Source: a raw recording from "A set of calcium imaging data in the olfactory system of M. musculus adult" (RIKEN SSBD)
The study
Two-photon GCaMP imaging in living adult mice, in sensory neurons, their axon terminals in glomeruli, and mitral/tufted cells, comparing activity during nasal airflow (natural, pulsed or continuous) and during odors at several dilutions.

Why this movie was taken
It is one trial of a series pairing guaiacol or acetophenone with periodic or continuous airflow. Here the odor is acetophenone 1:100 with periodic airflow, one artificial sniff per 0.6 s (both inferred from file labels, the sniff period also from the series' signals). The signal is from mitral/tufted cells, inferred to be their dendrites in glomeruli; GCaMP variant not recorded. Both panels show the same 509 x 24 µm strip. Top: fluorescence (gray, brighter when calcium rises). Bottom: dF/F against the mean of 47-52 s: black no change, red +30%, yellow +80%, white +150% or more, blue -25%, cyan -50%; blurred by 4 µm. 207 frames, 0.106 s apart, each the mean of 3 scans, cover 47.0-68.8 s of a 76 s recording. Odor onset, about 54 s, is inferred, not recorded; its end is not given. No motion or bleaching correction.

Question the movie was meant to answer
Does calcium signal in the strip change around odor delivery under pulsed airflow, and if so where, when, in which direction, and with any relation to the sniff rhythm?

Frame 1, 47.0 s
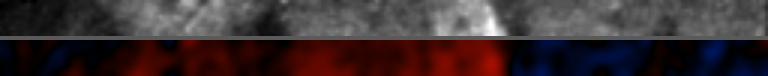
The strip crosses the input layer of the olfactory bulb, where mitral and tufted cells send apical dendrites into glomeruli. Each glomerulus gathers axons from sensory neurons expressing one odorant receptor, and their glutamate depolarizes the dendrites, so calcium enters and GCaMP brightens. Periglomerular and short-axon cells shape that drive through inhibition. In other work, sensory neurons also respond to airflow itself, probably mechanically, in about half of glomeruli and without added odor [PMC13116878]. Here artificial sniffs every 0.6 s supply that rhythm, and acetophenone will test whether odor adds to it, suppresses it or shifts its timing, glomerulus by glomerulus.

Before the inferred odor onset, the dendrites are already active, and unevenly so. The brightest territory sits roughly 15% above its 47-52 s mean, while its dimmer neighbor on one side and a more distant patch are raised by half that or less. Just across the brightest territory's sharp border, the next neuropil lies slightly below its mean. The step at that border fits separate glomeruli with their own input or sniff phase, though tissue motion could sharpen such an edge. High resting brightness alone may reflect more indicator or denser dendrites. One frame cannot tell whether this is a sniff peak; the coming cycles should.

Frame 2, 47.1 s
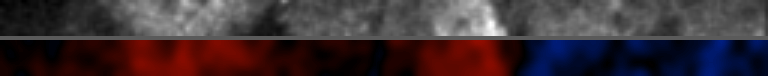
The dendrites' calcium levels diverge over this tenth of a second, which suggests that neighboring glomeruli occupy different phases of the sniff cycle. The dim neuropil beside the brightest territory falls from roughly 8% above its mean to near it, while the more distant patch climbs to about 13%. The brightest territory stays raised, and the neuropil across its sharp border remains slightly below its mean.

Opposite changes in the same interval argue against one shared rise and fall or a uniform brightness shift. Sensory input probably reaches these glomeruli at different delays after each air pulse, with local inhibition helping to end the earlier response. The changes are only a few percent, and GCaMP's slow calcium unbinding usually stretches decay over a tenth of a second or more, so noise or slight tissue movement could contribute. The phase reading holds only if the same order returns about 0.6 s later. This is still before the inferred odor onset, so acetophenone is probably not involved.

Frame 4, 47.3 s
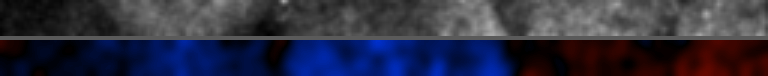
The dendrites on one side of the sharp border are emptying of calcium while those across it begin to fill, so the two groups look close to opposite phases of the sniff cycle. The dim neuropil drops below its mean first. The brightest territory follows, from about 13% above to 10% below in 0.2 s, and the distant patch falls last. Across the border, the signal climbs from below its mean to slightly above, most clearly at the far end.

The steady decline over successive frames, with the border staying in place, makes noise or sideways movement a weaker explanation than the last note allowed, though a shift in depth remains possible. Probably sensory drive from the last air pulse has ended and calcium is being pumped out, while the later group receives delayed input or is released from inhibition. The values below baseline need not mean suppression, because that mean averages peaks and troughs of many sniffs. Whether the rise returns each 0.6 s is still untested.

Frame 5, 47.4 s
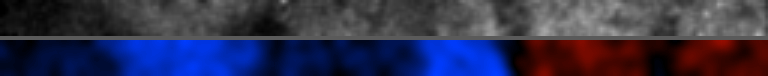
The dendrites that emptied first are now the first to recover, so the staggered sniff phases hold through a turning point. The dim neuropil climbs from about 13% below its mean to 6% below. The adjoining territory at the sharp border sinks further, to roughly 22% below, and the distant patch, last to start falling, deepens to a similar level. The dim neuropil has gone from raised to trough in about 0.3 s, as expected for half of a 0.6 s cycle, though a full cycle is still needed. Its early upturn probably reflects sensory drive from the next air pulse.

Across the border, dendrites keep filling, but only to about 10% above their mean, in two patches separated by a dim gap that stays near baseline. These are probably two glomeruli with little labeled dendrite between them, so the earlier "later group" may be two units in similar phase. With some regions rising and others falling, bleaching or a uniform brightness change cannot explain the pattern.

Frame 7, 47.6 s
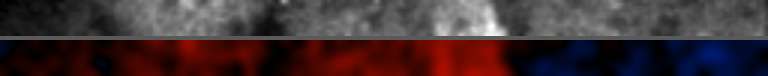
The dendrites have completed one cycle in about 0.6 s, so the staggered pattern returns on the artificial sniff's schedule. The dim neuropil again leads, already about 12% above its mean at 47.5 s while the brightest territory is only back near its mean and the distant patch still below. The brightest territory then refills, from about 22% below to 17% above in 0.2 s, and the distant patch follows to about 8%. This restores roughly the arrangement at 47.0 s. Probably the new air pulse has driven sensory axons, and glutamate has reopened calcium entry in these dendrites at glomerulus-specific delays.

Across the sharp border, dendrites empty over the same interval, falling from about 10% above to slightly below their mean. The far patch is slightly ahead of the nearer one, but by less than a tenth of a second, so the two units nearly share a phase. A single repeat is encouraging but not proof, and breathing-linked depth movement would also recur. The rhythm precedes the inferred odor onset, giving a baseline for judging acetophenone.

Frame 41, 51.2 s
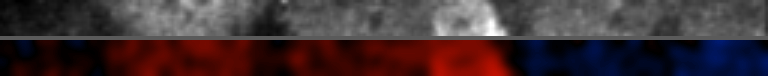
The dendrites are still locked to the artificial sniff, with the same glomerular order and similar amplitude. About six 0.6 s cycles after 47.6 s, the strip is back in nearly the same state. The brightest territory is roughly 17% above its mean, the dim neuropil and distant patch are about 10% above theirs, and the dendrites across the border are slightly below theirs.

Within the latest cycle the dim neuropil again emptied and refilled about 0.1 s ahead of the brightest territory and distant patch, both of which reached about 20% below their means. Across the border, dendrites peaked during that trough, but by only 5-10%. This stagger weakens depth movement as the sole cause, since one shared motion should move regions together or oppositely, not in sequence. In another trial of this series with continuous instead of pulsed airflow, the 0.6 s rhythm is absent from all these units before odor, so the air pulses themselves drive it.

The lack of obvious fading suggests that each air pulse renews sensory drive with little adaptation, while inhibition probably helps set the delays. This gives a stable baseline before the inferred odor onset.

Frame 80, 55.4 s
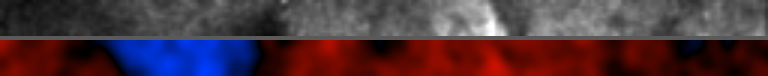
Acetophenone has probably reached the epithelium with the air pulse at about 54.6 s, because these glomeruli no longer share the air-driven pattern: several gain drive and one loses it. Within one frame the dim neuropil beside the brightest territory jumps from its mean to about 78% above it, and the neuropil beyond the distant patch, formerly near baseline, reaches 35-45%. Both then decline, the dim neuropil falling to about 20% within 0.4 s and regaining only about 25% at 55.1-55.2 s. This fits a strong early response that weakens as receptors adapt or inhibition builds, with residual calcium filling the former trough.

The distant patch stays 5-20% below its mean for a whole cycle. Having lost its peaks, it now looks suppressed, unlike the earlier brief dips. Lateral inhibition through periglomerular and short-axon cells, or reduced sensory drive, could do this. In other work suppressed dendrites nearly always received less glutamate too, which favors reduced drive [PMC8059884].

The brightest territory keeps its rhythm with a shallower trough. Across the border, the far unit peaks near 33% at 55.0 s, and 0.1-0.2 s later its neighbor reaches about 20%, more than double its former peaks, so both gain drive, most of a sniff after the dim neuropil. Opposite, glomerulus-sized shifts argue against bleaching or motion alone.

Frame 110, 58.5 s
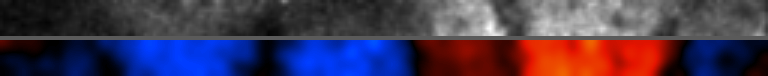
Activity has shifted across the sharp border: the dendrites of the near unit there now carry the strongest response, while most neighboring units are quiet. That unit's calcium climbed steeply at 55.6-55.8 s, about one sniff after the first excitation elsewhere, peaked at about 75% at 56.9 s, and now swings between roughly 30% and 70%, where its pre-odor peaks were 10% or less. Its calcium therefore no longer empties between sniffs, although the peaks and troughs have begun to sag. It still peaks close to the brightest territory's trough, only about 0.05 s earlier than before odor, so acetophenone appears to have added tonic and phasic drive with little change of sniff phase. The gain delayed by one sniff probably reflects sensory input building over the first inhalations, or release from inhibition.

The dim neuropil has gone from excitation, through its mean at about 55.6 s, to about 22% below it with its rhythm almost gone; this is suppression, not just weakening. The distant patch remains at 20-30% below with a small residual ripple, and the far unit, after peaks that shrank with each sniff, is mostly slightly below its mean. Lateral inhibition from the newly driven unit could explain this, as could desensitized sensory neurons that no longer follow airflow. The brightest territory still cycles between about +15% and -20%, so air pulses continue and signal loss is local.

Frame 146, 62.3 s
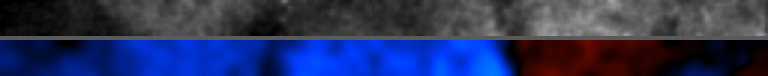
The acetophenone-driven pattern breaks up, probably because the odor ends near 60.5 s, ten sniffs after it began, and the glomerular units do not recover together. The distant patch regains its sniff rhythm at about 60.8 s and by 62.0-62.1 s rises from about 20% below its mean to just above it before emptying again. Its suppression was therefore reversible, probably as airflow-locked sensory input returned or inhibition waned, and bleaching cannot explain the earlier loss.

The near unit across the sharp border kept a sagging sniff-locked response until 60.4 s, then held at 54-63% from 60.5 to 61.2 s without its usual trough, and fell in about a second to 5-8% at 62.1-62.3 s with almost no rhythm. The missing trough suggests a last burst of input or release from inhibition as odor leaves; the collapse fits loss of odor drive.

The dim neuropil stays 23-26% below its mean without a clear rhythm. The brightest territory keeps its phase but drops abruptly at about 60.6 s, from peaks near +15% to a swing between about -30% and its mean, so suppression or adaptation now reaches it too. The far unit keeps its opposite rhythm, close to its pre-odor size.

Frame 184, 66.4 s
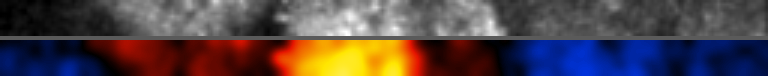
Activity has switched back across the sharp border, although the odor has probably been off for several seconds. The dim neuropil, suppressed and almost unrhythmic until 63.3 s, stirs at 63.4 s, crosses its mean at 64.0 s and gains height with each sniff, from about 40% at 64.7 s to 75% at 65.8 s. It now has the strongest sniff-locked response, swinging from about 10% to 85% above its mean and rising most steeply within 0.1 s. It cycles about 0.2 s after the brightest territory, whereas at baseline it led by about 0.1 s, so its timing has shifted as well as its gain.

Its strong responses at odor onset and again now would fit sensory neurons that desensitize or enter depolarization block at high acetophenone and regain firing as the odorant lingering in the mucus falls; such block has been seen in sensory neurons lacking olfactory marker protein [PMC7198493]. Post-inhibitory rebound is an alternative.

The brightest territory and distant patch have recovered near-baseline rhythms, from about -20% to +15%, so air pulses persist and their suppression was reversible. The near unit has lost its tonic drive and stays about 15% below its mean with little rhythm, while the far unit keeps its opposite rhythm at about half size on a lowered mean. Adapted input or lateral inhibition from the rebounding neighbor could hold them down.

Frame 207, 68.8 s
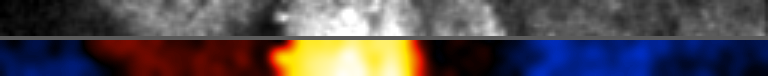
The rebounding glomerulus beside the brightest territory is still gaining drive: its dendrites now reach about 110% above their mean on average, nearly 140% in places, and their troughs have risen from about 10% to 20-35%. Its sniff rhythm persists on this raised calcium, so each air pulse probably arrives before earlier calcium is cleared. Its steep refilling comes as the brightest territory peaks, and the lag of about 0.2 s has not changed since the rebound began, even as the response grew. Weaker, later sensory spiking as acetophenone washes out could explain the delay, but the larger response also needs recovery from desensitization or block, or reduced inhibition. Residual calcium may hide some of the early rise.

The brightest territory and distant patch still cycle together, from about -20% to +20%, so the airflow timing is intact. The near unit stays about 15% below its mean, while the far unit briefly returns to its mean during their trough, a faint sign of its opposite rhythm.

Acetophenone has thus probably left glomerulus-specific changes in gain, sign and phase, not one shared response, and this unit has not returned to baseline by the end.

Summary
Sensory axons excite mitral/tufted dendrites in each glomerulus, while local inhibition shapes the drive. Before odor (47.0-54.4 s), artificial sniffs renewed calcium every 0.6 s. The dim neuropil led the brightest territory and distant patch by about 0.1 s, and the units across the sharp border cycled nearly opposite, with swings of only 5-10%. In another trial with continuous airflow this rhythm is absent, so air pulses, not tissue motion, drive it.

At 54.6 s the dim neuropil was excited, then suppressed from about 55.6 s. The distant patch lost its peaks but recovered rhythm from 60.8 s, while the brightest territory kept cycling, dipping only at about 60.6-63 s. The near unit across the border gained drive from 55.1 s, strongly by 55.8 s. It kept a sniff ripple until about 60.4 s, held high until 61.2 s, collapsed by 62.3 s, then stayed about 15% below its mean. The dim neuropil rebounded from 63.4 s, reaching about 110% at 68.8 s and lagging the brightest territory by a steady 0.2 s. Desensitization or block of sensory neurons, followed by recovery, probably contributes, as may inhibition.

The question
Yes: calcium changes around the inferred odor onset, with glomerulus-specific direction and timing. The near unit rises from about 55.1 to 62 s, then falls below its mean. The dim neuropil rises, falls and rebounds (54.6, 55.6-63.3 and 64.0-68.8 s). The distant patch is reversibly suppressed (54.6-62 s). The 0.6 s rhythm predates odor and persists in the brightest territory; elsewhere it rides on raised calcium, weakens or shifts.

The movie answers the question largely. A second acetophenone trial repeats the sequence almost exactly, and guaiacol trials give a different pattern (the near unit is not excited, the distant patch is), so odor identity shapes the changes. Odor pulses in the continuous-airflow guaiacol trial stop near 60.5 s, when several units here change together, so the odor probably ended then. But odor timing and airflow are unrecorded, and no odor-free trial was available. The detector offset was not subtracted, so true percentages may be larger.

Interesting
1. The dim neuropil goes from excitation through suppression to a larger response about 3 s after the probable odor end, and from leading the brightest territory to lagging it. It recurs in the second acetophenone trial and not with guaiacol. Sensory neurons may enter block at high concentration and recover as odor clears; post-inhibitory rebound is an alternative. The sequence is clear, the cause uncertain. Image sensory terminals and dendrites together across dilutions, with recorded odor concentration.

2. Units across the sharp border cycle nearly opposite before odor, and the near unit nearly keeps that phase while strongly driven. Delayed airflow input or inhibition could set it. I am confident of the phase and, given the continuous-airflow trial and sideways shifts of only about 0.1 µm, that motion contributes little. Vary sniff period, block inhibition locally, and include a calcium-insensitive label.

3. The near unit stays below its pre-odor mean for over 6 s after its drive collapses, with little rhythm. This could be adapted sensory input or inhibition from the rebounding neighbor. Bleaching is unlikely to be the main cause: the undershoot repeats in the second acetophenone trial, is absent in this unit with guaiacol, and the brightest territory returns to baseline. Record longer, repeat without odor, and silence the neighbor's input.

